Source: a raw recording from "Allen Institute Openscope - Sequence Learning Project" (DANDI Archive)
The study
Head-fixed mice on a running wheel passively watch three 2 s greyscale natural clips (A, B, C) during two-photon imaging of four visual areas at two depths each. Random-order sessions precede and follow training on A-B-C. It asks whether cortical neurons come to predict a learned sequence, and whether this is common to several areas.

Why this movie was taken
One of many recordings, not chosen for what it shows; random clips and grey screen, with no earlier A-B-C training on record. Awake male 680787, 96 days, Cux2-CreERT2;Camk2a-tTA;Ai93: GCaMP6f in upper-layer excitatory neurons brightens when a cell fires. Posteromedial visual cortex (PM), 175 µm deep, 21 min into the session. Left: fluorescence, fixed contrast. Right: dF/F against each pixel's clip median, 0 to +37%, extra smoothing; flickering speckle is noise. 142 frames over 59.26 s, about 0.42 s each (4 raw frames averaged, so fast events blur); 1.2 µm pixels. Motion-corrected by the authors; no bleaching correction by the preparers. Stimuli change every 2 s from 0.8 s; grey at 20.8 and 52.8 s, clips otherwise. Running (3 s means): 12-35 cm/s at 0-15, 21-36 and 48-59 s; 0-2 at 15-21 and 36-48 s.

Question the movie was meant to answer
Which cells, if any, change in fluorescence, when, and is there any relation to the stimuli or running?

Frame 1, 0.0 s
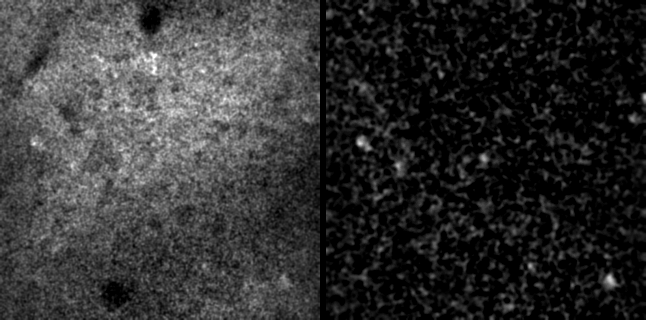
This is a patch of upper-layer posteromedial visual cortex in an awake mouse, where excitatory neurons sit in a dense felt of dendrites and axons. When one of them fires, calcium enters through voltage-gated channels and GCaMP6f brightens within about a hundred milliseconds, then fades over several hundred, so each 0.42 s frame merges spikes into bursts. The diffuse glow is mostly neuropil with dim resting cells. Blood vessels carry no indicator and probably account for the large dark round gaps and the oblique dark streak.

PM receives input from primary visual cortex and higher-order thalamus, and in other mouse studies running changes the gain of visual cortical responses. The movie can therefore test whether cells follow the 2 s clips, the grey screens or running bouts; with no prior training on record, it can serve only as a baseline for learned prediction.

The mouse is now running with a clip on screen, yet activity is sparse. A few soma-sized spots stand above their own medians, clearest near the left edge and at lower right, with weaker candidates between. The bright squiggle below the upper vessel shows no comparable dF/F rise, so it is probably steadily fluorescent rather than firing. One frame cannot link any cell to clip or running.

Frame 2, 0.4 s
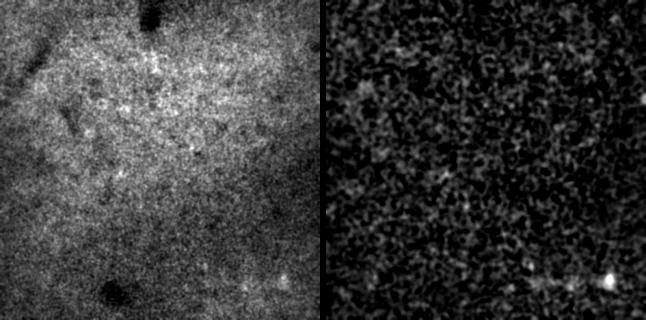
The lower-right neuron is still firing, or at least still holding raised calcium: it stands further above its own median than before, about 110% over its surroundings against 80%, while the small signal at the right margin persists. Two fainter spots have appeared beside the lower-right cell, but one frame cannot separate them from noise.

The spots near the left edge and in the middle have sunk into the speckle. GCaMP6f can fade this much in 0.42 s after a brief burst, so they have probably stopped firing. The vessels, the left gap and the bright squiggle stay in place with no more change than frame noise gives, so loss of focus is a weaker explanation.

Meanwhile the glow of the whole field rises by about 7%. Dendrites and axons of many cells could be taking up calcium together, although blood volume or a small movement could also change the glow, and one step cannot tell them apart.

The same clip is still on screen, so no stimulus change explains these differences.

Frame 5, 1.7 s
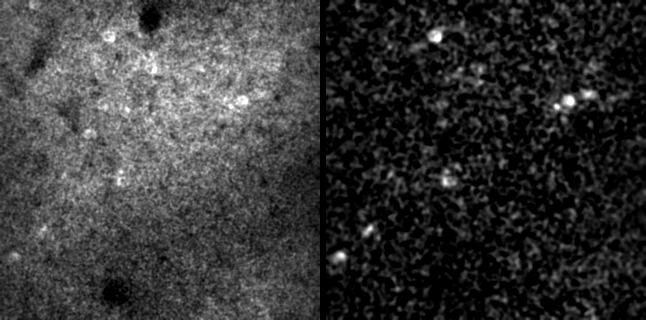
Different neurons take over within about a second: the lower-right cell fades at 0.8 s and is lost in the speckle by 1.3 s, as expected when firing stops and calcium is cleared. At 0.8 s one cell right of centre and one near the centre are raised, and the right-hand one is still up at 1.3 s. A soma-sized cell left of the upper vessel then brightens at 1.3 s and stays bright now. Its two-frame rise makes it the best candidate yet for a real burst.

By 1.7 s a row of three spots at right, two at lower left and a spot just below the central site of 0.8 s have also risen. Their simultaneous onset might reflect shared input. The vessels and the left gap show no change beyond frame noise, so movement into focus is unlikely to have revealed all of them at once.

Clip A began at 0.8 s, so the upper cell's rise about 0.5 s later could be visually driven; only repetition can test that, and running continues throughout.

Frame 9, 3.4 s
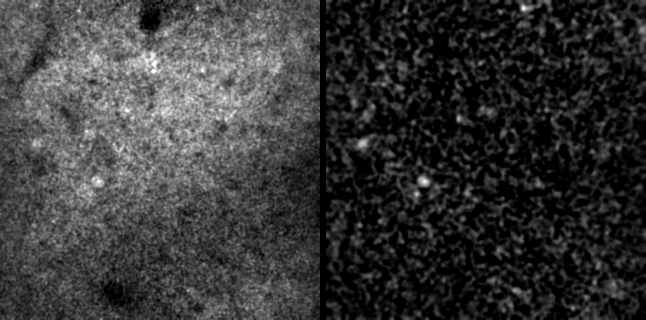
The neurons active at 1.7 s fall quiet together, and a different few brighten after clip C starts at 2.8 s. The upper cell is still clearly raised at 2.1 s, at about three quarters of its 1.7 s signal, and is lost by 2.5 s, a decay that suits GCaMP6f after firing stops. The row at right and the central and lower-left spots vanish within one frame. The tissue landmarks hold steady through that drop, so it reads as brief firing followed by calcium clearance, fast though it is for this indicator.

At 2.9 s a cell just below the earlier row brightens for a single frame. By 3.4 s another lights up left of the former central group, with a weaker one toward the left edge at the same site as the left-edge spot of 0.0 s. That site may therefore be one neuron firing twice; clip B was showing at the first rise and clip C at this one. The timing allows responses to the new clip, but continued running and single trials cannot establish them.

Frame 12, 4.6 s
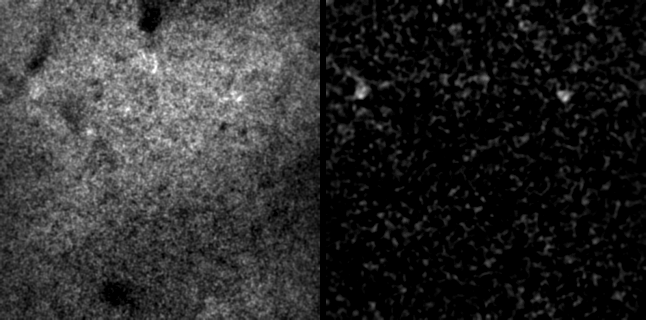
The two cells raised at 3.4 s do not sustain their activity: both are gone by 3.8 s, as a brief burst followed by calcium clearance would leave them, though a single raised frame keeps them less secure than longer events.

By 4.6 s two other sources have risen, one near the left edge, above the earlier left-edge spot, and one at upper right. The right-hand source is raised at 3.8 s, nearly lost at 4.2 s, then back in the same place, which could be one neuron firing two bursts. The squiggle and the vessels show no matching change, so the dip is not explained by the tissue leaving focus.

Clip C has been showing since 2.8 s, so the 4.6 s rises do not follow a stimulus change; they could reflect later clip content or spontaneous firing. Most of the field remains quiet despite running.

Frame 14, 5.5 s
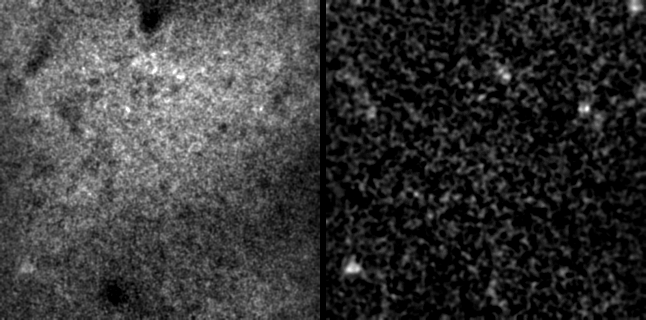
Activity passes to a new handful of neurons around the clip change at 4.8 s, when clip C repeats. By 5.0 s a soma-sized cell just below the left-edge source, beside the left gap, brightens strongly, and at 5.5 s it is only faintly raised, a sharp rise and quick fall that suits one brief burst and GCaMP6f decay. Its left-edge neighbour fades more gradually from 4.6 s, while the upper-right source is lost by 5.0 s.

At 5.5 s four others stand out: a lower-left cell, also plain in raw fluorescence, one beside the squiggle, one at right just beyond the 4.6 s source, and one in the upper-right corner. They could be driven by the clip at staggered latencies, or fire spontaneously; the vessels and gap stay as they were.

The glow of the whole field also climbs by about 11% between 4.6 and 5.5 s, which lifts the speckle. Neuropil input shared by many processes would do this, but so could blood volume or a small movement.

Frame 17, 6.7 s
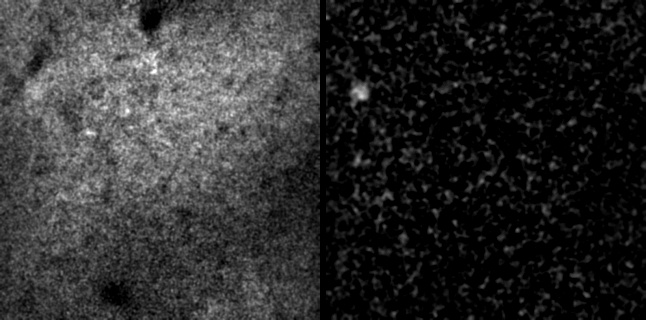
The four neurons raised at 5.5 s fall silent at different rates. The right-hand cell stays about 45% above its surroundings through 5.9 and 6.3 s and is lost by 6.7 s, so it keeps firing for about a second before its calcium clears. The lower-left cell is only faint by 5.9 s, and those beside the squiggle and in the upper-right corner are already gone, as expected after briefer firing.

At 6.7 s a soma-sized source near the left edge brightens from nothing clear at 6.3 s, and it shows in raw fluorescence too. It sits exactly where the left-edge source of 4.6-5.0 s was, so it is probably the same neuron in a second burst. The clip restarts at 6.8 s, too close to this averaged frame to tell whether its rise leads or follows the switch.

The field-wide glow sinks steadily after 5.5 s, by about 9%, despite continued running. The earlier increase was therefore transient and not a simple copy of running.

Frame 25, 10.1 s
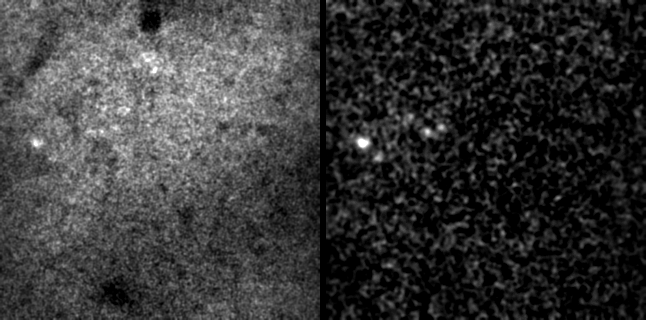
Two neurons now give the clearest bursts so far, after clip B starts at 8.8 s. A compact cell near the left edge and another left of centre are near baseline at 8.8 s, brighten together at 9.2 s and peak at 9.7 s, when the left one is about twice its surroundings. The left cell stays bright at 10.1 s, so firing outlasts one frame or calcium clears slowly. The central cell has faded by more than half while a close neighbour rises beside it. The left cell occupies the site raised at 0.0 s, also during clip B, and at 3.4 s. Shared input from clip B could drive both, but this is one full trial during continued running.

The separate left-edge source of 4.6 and 6.7 s, above this cell, fades by 7.1 s and returns at 8.8 s, probably a further burst. A bright source cut by the upper border is raised at 7.6 and 8.0 s and gone by 8.4 s. The vessels and gap do not change with either event, so firing explains them better than focus.

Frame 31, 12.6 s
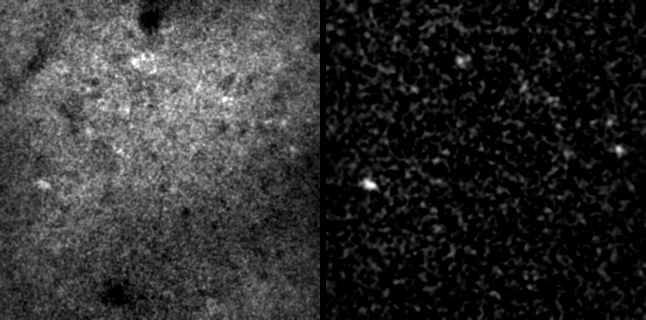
The neuron near the left edge repeats its response when clip B is shown again. Its signal almost vanishes by 10.5 s, returns at 11.3 s, saturates at the same spot at 11.8 s and is faint by 12.2 s. Its central neighbour returns with it, more weakly. The left cell peaks 0.9-1.0 s after both clip B onsets (8.8 and 10.8 s), while no comparable burst followed clip A at 0.8 s or the clip C onsets at 4.8 and 6.8 s, and only a weaker one followed C at 2.8 s. That pattern favours visual drive by clip B, though two complete repeats during running cannot establish it. The left gap and vessels hold steady through its loss and return, so movement is an unlikely cause.

A cell right of the upper vessel saturates only at 12.2 s and has lost more than half its signal by 12.6 s, consistent with a brief burst. A lower-left cell then rises sharply, with weaker ones near the right margin and at the left end of the squiggle, before the 12.8 s switch. The squiggle's own brightness does not otherwise change, so its left end may contain a neuron that has fired.

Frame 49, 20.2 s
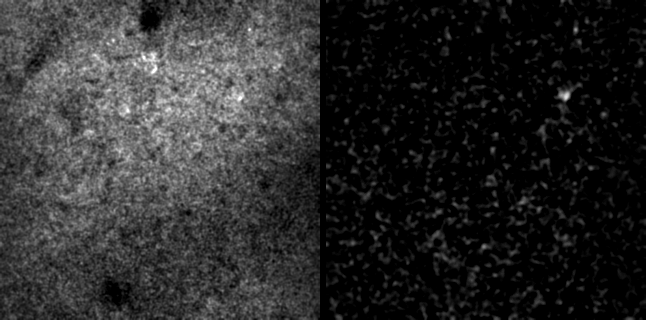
A new group of neurons fires while the mouse stands still. A cell just right of the left gap is raised at 13.0-13.4 s, then the field falls almost silent through 16.0 s as running ends, and its glow sinks. In the frame that begins with clip A at 16.8 s one right-hand cell saturates. It fires on to 18.5 s, peaking at 18.1 s, the longest event so far. At 17.7 s three others well apart join it: one at the upper border, one left of centre and one at lower left, a different cell from that of 12.6 s. The last two are still raised at 18.1 s, and all four are gone by 18.9 s. Shared input from clip A is possible, but this is one trial.

Running is clearly not required for such bursts. The left-edge neuron, however, stays silent when clip B plays at 14.8 and 18.8 s during standing and is barely raised at 13.4 s as the mouse slows. Running or arousal may therefore affect its response. The field's glow reaches its lowest point yet at 18.9 s, about 12% below its median, consistent with low neuropil activity at rest.

By 20.2 s only one cell, at upper right, is raised, at the same site as at 3.8-4.6 s, so that neuron has probably fired again.

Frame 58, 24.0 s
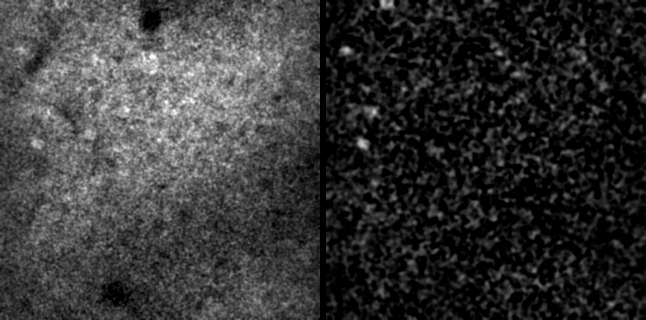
Two neurons fire strongly while the screen is grey and the mouse starts running again. A cell beside the left gap, at the site of the 5.0 s burst, and another at upper right, just above the cell of 20.2 s and distinct from it, are not raised at 21.4 s, rise together at 21.9 s, and stay up for about 1.3 s until 23.1 s; both saturate at 22.7 s. The left one appears as a ring in raw fluorescence, as expected of GCaMP6f excluded from a nucleus. By 23.5 s both are nearly gone and they stay weak at 24.0 s. The gap and vessels do not change, so falling calcium explains the loss.

They rise about 1 s after grey onset, as running resumes, so clip offset, arousal or spontaneous firing remain possible. Clip content is not required.

Clip B returns at 22.8 s, and the left-edge neuron of 9.7 and 11.8 s brightens again at 23.5 s, 0.7 s after onset, and is fading at 24.0 s. This is its third burst after a clip B onset, and the first since running resumed. The field's glow has recovered to about 6% above its median, 11% higher than at 20.2 s, possibly from running-related neuropil activity.

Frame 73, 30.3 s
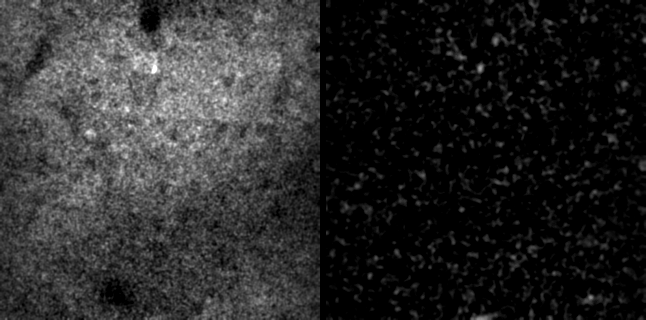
Several neurons fire in turn as the mouse keeps running, and the field is almost silent by 30.3 s. A soma near the upper-left corner flares at 24.8 s to well over twice its surroundings and is mostly gone by 25.2 s. The cell beside the left gap saturates again at 25.2 s, is lost by 26.1 s and fires once more at 27.3 s. The left-edge neuron below it rises after clip B restarts at 24.8 s, peaks at 25.6 s, 0.8 s after onset, and is still raised at 26.1 s. Its latency repeats that of the earlier clip B trials, which strengthens the case for visual drive. The right-of-centre cell of 12.2 s also returns at 26.1 s.

Clip C starts at 26.8 s. At 27.7 s a source cut by the left border, a lower-right cell and a weaker one right of centre rise together; the border source lasts to 28.6 s, while the upper-left soma returns at 28.2-28.6 s. Shared drive by clip C is possible but rests on one trial. The left-edge neuron stays silent for clip C here and for clip A from 28.8 s.

At 30.3 s the lower end of the squiggle is only slightly raised, too weak to call. Such quiet during running argues against locomotion alone driving these cells, and the weak speckle reflects a low field-wide glow.

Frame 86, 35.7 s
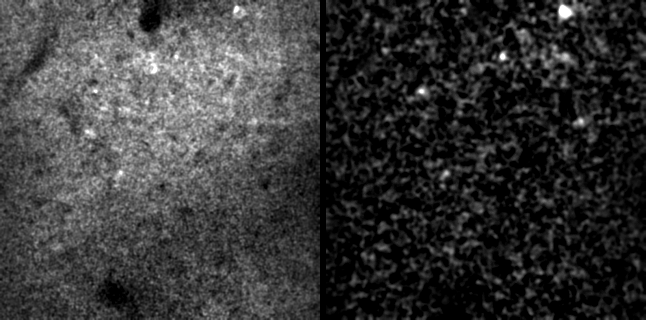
The quiet at 30.3 s breaks, and different neurons fire one after another. After the field stays quiet at 31.1 s, the left-edge neuron and its central companion of 9.7 s brighten together at 31.5-31.9 s, with the left one peaking 1.1 s after clip B starts at 30.8 s. It returns more weakly at 33.6 s, 0.8 s after clip B repeats at 32.8 s. By now most clip B presentations during running have been followed by its burst, while clips A and C have not, so clip B is probably what drives it.

Other cells do not follow that pattern. A cell at the left end of the squiggle, raised before at 12.6 s, saturates at 32.8 s, too close to the switch to be its response, and is fading at 33.2 s. A source cut by the upper border rises at 33.6 s, saturates at 34.0 s and lasts to 34.5 s.

Clip A begins at 34.8 s. At 35.3 s a compact body at the lower end of the squiggle saturates, and the right-hand cell of 16.8-18.5 s is raised again. At 35.7 s the upper-border cell of 17.7 s saturates, with four smaller spots elsewhere. The right-hand and border cells thus fired during this clip both times, which permits visual drive but gives only two matching trials. The field's glow is also high, with no jump in the tissue landmarks. Running continues throughout, through both quiet and active moments.

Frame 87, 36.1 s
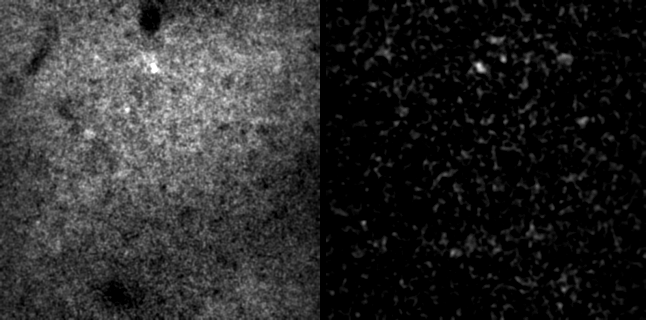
Firing drops within one frame as the running bout ends, leaving the field nearly quiet, and the glow of the whole field falls with it by about 12%. The upper-border cell right of the vessel falls from display saturation to about an eighth of its rise. That is fast for GCaMP6f after so strong a signal, and its single-frame rise stays less secure as firing; but the vessels, gap and squiggle stay as they were at 35.7 s, so a depth shift is not supported.

Two of its weaker companions, one right of the squiggle and the right-hand cell first raised at 35.3 s, stay raised in place, the latter hardly weakened, as does a soma-sized patch at upper right. Decaying or continuing activity is plausible for these; the two on the left are lost or fading into the speckle.

The signal at the lower end of the squiggle lies on the body that saturated at 35.3 s. Residual calcium or renewed firing of that cell therefore explains it better than focus.

The fall in glow probably reflects less neuropil activity as running and arousal wane, although blood volume or slow movement could contribute. No clip has changed since 34.8 s.

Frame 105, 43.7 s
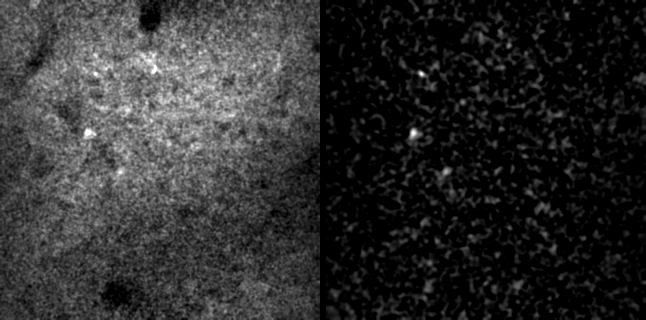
Single neurons keep firing at scattered sites while the mouse stands still, which again shows that locomotion is not required, yet activity is sparser than in the running before. The upper-right neuron of 4.6 and 20.2 s fires again at 37.0 s, partly as a ring, and the upper-border cell of 35.7 s returns for one frame at 37.4 s. At 38.7 s a cell below centre and one cut by the lower border are weakly raised; both are gone by 39.9 s. A soma at upper right brightens as a clear ring at 42.4 s, its dim nucleus showing excluded GCaMP6f, and is lost by 42.9 s.

The most informative cell lies just below and right of the left gap, where one also rose at 13.0 s. It brightens at 39.1 s, peaks at 39.5 s and is fading at 39.9 s, then saturates at 43.3 s and is fading now. Both rises start 0.3-0.5 s after clip A onsets (38.8 and 42.8 s), which permits visual drive, but clip A at 40.8 s brought no burst. The gap holds steady throughout, so firing is the better reading.

The small upper-left spot sits on a bright point and is less secure. The field's glow stayed about 8-10% below its median at 36.6-38.2 s and recovers close to it by 43.7 s without running, so that recovery does not need locomotion.

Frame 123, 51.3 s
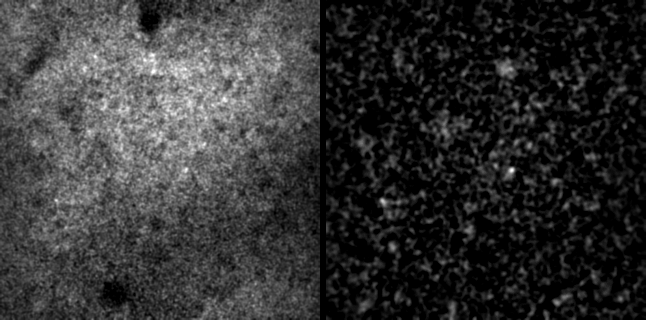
Individual neurons keep firing in brief, scattered bursts across the change from standing to running. The cell by the left gap is back near its median by 45.0 s yet still visible in raw fluorescence, so its dF/F fell without it leaving focus, which supports a real burst at 43.3-43.7 s. Another cell beside the gap is raised at 44.6 s.

The right-hand cell of 16.8-18.5 and 35.3 s saturates at 46.2 s, late in clip A, while the mouse stands, and is gone by 47.5 s. All its strong bursts have come during clip A, though at different delays, and most A presentations brought none. A compact source at the right margin is raised from 46.7 to 47.5 s, starting in the frame that spans the 46.8 s switch, so it cannot safely be called a response. The upper-left soma rises from 47.5 s and peaks at 48.3 s, and a cell right of the oblique streak flares at 47.9 s for one frame. The recurrent upper-right neuron saturates at 48.8 s.

Clip B returns at 48.8 s with running, and the left-edge neuron brightens at 49.6 s, 0.8 s after onset, weaker than before. A cell right of the squiggle saturates at 50.9 s, with the upper-left soma; the diffuse patch at 51.3 s is its fading calcium. The field's glow jumps about 14% between 45.8 and 47.5 s, near the return of running, then falls sharply by 48.8 s, so it does not simply track locomotion.

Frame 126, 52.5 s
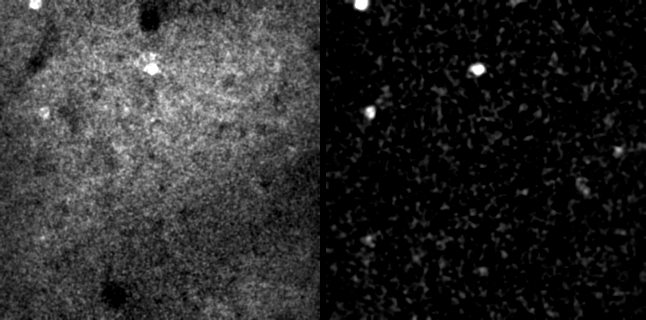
Two neurons begin strong bursts together near the end of clip B, and a third follows. One is cut by the upper border near the left corner; the other is a compact body at the lower end of the squiggle. Neither is raised at 51.7 s, but both saturate dF/F at 52.1 s and stay bright in raw fluorescence at 52.5 s. Each lies where a burst was seen before, at 7.6-8.0 s for the border source and 35.3 s for the squiggle body, and the tissue landmarks hold steady, so both are probably neurons firing again.

By 52.5 s the soma beside the left gap, which fired at 22.7, 25.2 and 27.3 s, also brightens. A close pair of spots right of centre lasted only one frame, at 51.7 s, and is less secure. The left-edge neuron gave at most a faint rise at 51.3-51.7 s to this clip B presentation, so its response is not obligatory even during running.

The first two rises come about 1.3 s after the 50.8 s clip change and precede grey onset, so grey cannot have caused them. The field's glow weakens despite continued running.

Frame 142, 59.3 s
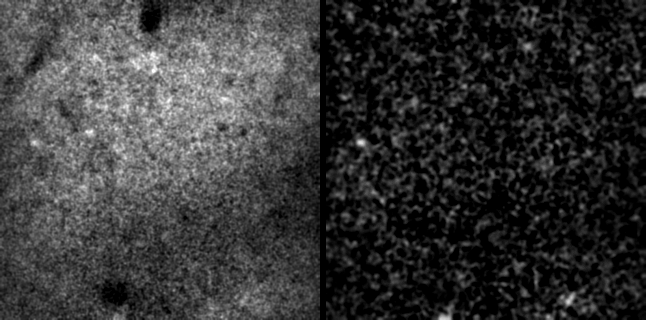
Neurons keep taking turns through the grey screen and after clips resume. The soma beside the left gap stays bright at 53.0 s, after the other two have faded, and is no longer raised by 53.8 s. An upper-right cell begins to rise at 53.0 s and saturates at 53.4 s, within about 0.6 s of grey onset. It gives the strongest burst of the minute, stays up as a ring through 54.6 s and decays over the next second to a faint remnant, then saturates again at 58.0 s with a clip showing. It lies about 70 µm from the upper-right cell of the first grey screen, so it is a different neuron, and grey is not required for it; the earlier grey-screen cell is only faintly raised, at 53.8 s. A lower-right cell peaks at 54.6 s, and one left of centre flares at 56.7 s.

The left-edge neuron fires after each return of clip B: it peaks at 55.9 s and at 57.6 s, 0.8-1.1 s after the 54.8 and 56.8 s onsets, is quiet between, and is rising again now, 0.5 s after the 58.8 s onset. It has now burst clearly in nine of thirteen fully seen clip B presentations and in none of fourteen of clips A or C, apart from one weaker rise to C at 3.4 s, so clip B most probably drives it. Two of its four misses came while the mouse stood.

The field's glow is about 11% below its median at 53.8 s and 7% above it now. Returning visual input to neuropil could contribute, but the glow had already weakened before grey.

Overall, this minute shows sparse bursts, mostly asynchronous, with one convincing clip-selective neuron and a quieter field in standing than in running.

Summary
Upper-layer excitatory neurons in PM receive visual and thalamic input. When they fire, calcium entry brightens GCaMP6f, which fades as calcium is cleared. Over this minute a few scattered neurons at a time fired briefly while most of the field stayed quiet. The clearest bursts were near the left edge (many times, first strongly at 9.7 s), at right during standing (16.8-18.5 s), in two cells during grey (21.9-23.1 s), near the upper-left corner (24.8 and 48.3 s), at the left border and lower right (27.7 s), at the upper border and the squiggle's lower end (52.1-52.5 s) and at upper right (53.4-55.1 s, the strongest). Many sites recurred: beside the left gap (5.0, 22.7, 25.2, 27.3, 52.5 s), upper right (4.6, 20.2, 37.0, 48.8 s), and two cells at the squiggle (32.8 and 35.3 s, and again later). The vessels, gap and squiggle kept their shape from frame to frame within noise; only a small, slow change of plane followed running. Sudden depth jumps therefore do not explain the bursts, though single-frame rises remain less secure.

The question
The movie answers much of it. One left-edge neuron is related to a stimulus: it burst in 9 of 13 fully seen clip B presentations, 0.7-1.2 s after onset, in none of 14 of clips A or C apart from one weaker rise to C at 3.4 s, and in neither grey screen. Comparing only presentations during running, it is 9 of 11 against 0 of 7. A match this selective is unlikely by chance even allowing for a search of the whole field. A cell left of centre joined it on three clip B trials, and a right-hand cell fired strongly only during clip A but in three of eight; these are suggestive. Most other bursts showed no consistent clip, and those at 22.7 and 53.4 s occurred in grey.

Running is not required for firing (17.7, 42.4 s) and does not guarantee it (30.3 s), but it mattered on average: about two raised sites per frame in running against one in standing, and a glow about 6% higher. The left-edge neuron missed both clip B presentations during standing, too few to prove gating. With only two standing bouts and a slow plane change, the cause is open. In a larger survey PM activity tended to fall with running speed during stimuli, with cells of both signs and more reliable responses [PMC8967903]. One minute before training cannot test learned prediction.

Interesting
1. The clip B neuron peaks late in the first half of a 2 s clip and skips some repeats. It may answer a particular feature or moment of the clip, with gain set by state. Confidence in the clip preference is high, in the state effect low. Check all repeats of A, B and C in this session, sorted by running and pupil, and then after training, when B should be predictable from A.

2. The field-wide glow is lower in both standing bouts and fell 12% in one frame as running stopped at 36.1 s, yet also sank during running at 53.8 s. Neuropil calcium is a good candidate; blood volume and depth are others. Another running mouse imaged in LM showed no such rise. Confidence is moderate for the change, low for its cause. Compare neuropil with pupil, running and depth, using a calcium-independent red label.

3. No field-wide synchronous flash of the aberrant kind stood out. Such events were seen in one of seven mice of this genotype and are usually absent from visual cortex even when present elsewhere [PMC5604087], so their absence here, with averaging that could blur brief events, says little about the rest of the brain. Check full-rate whole-field traces and LFP.

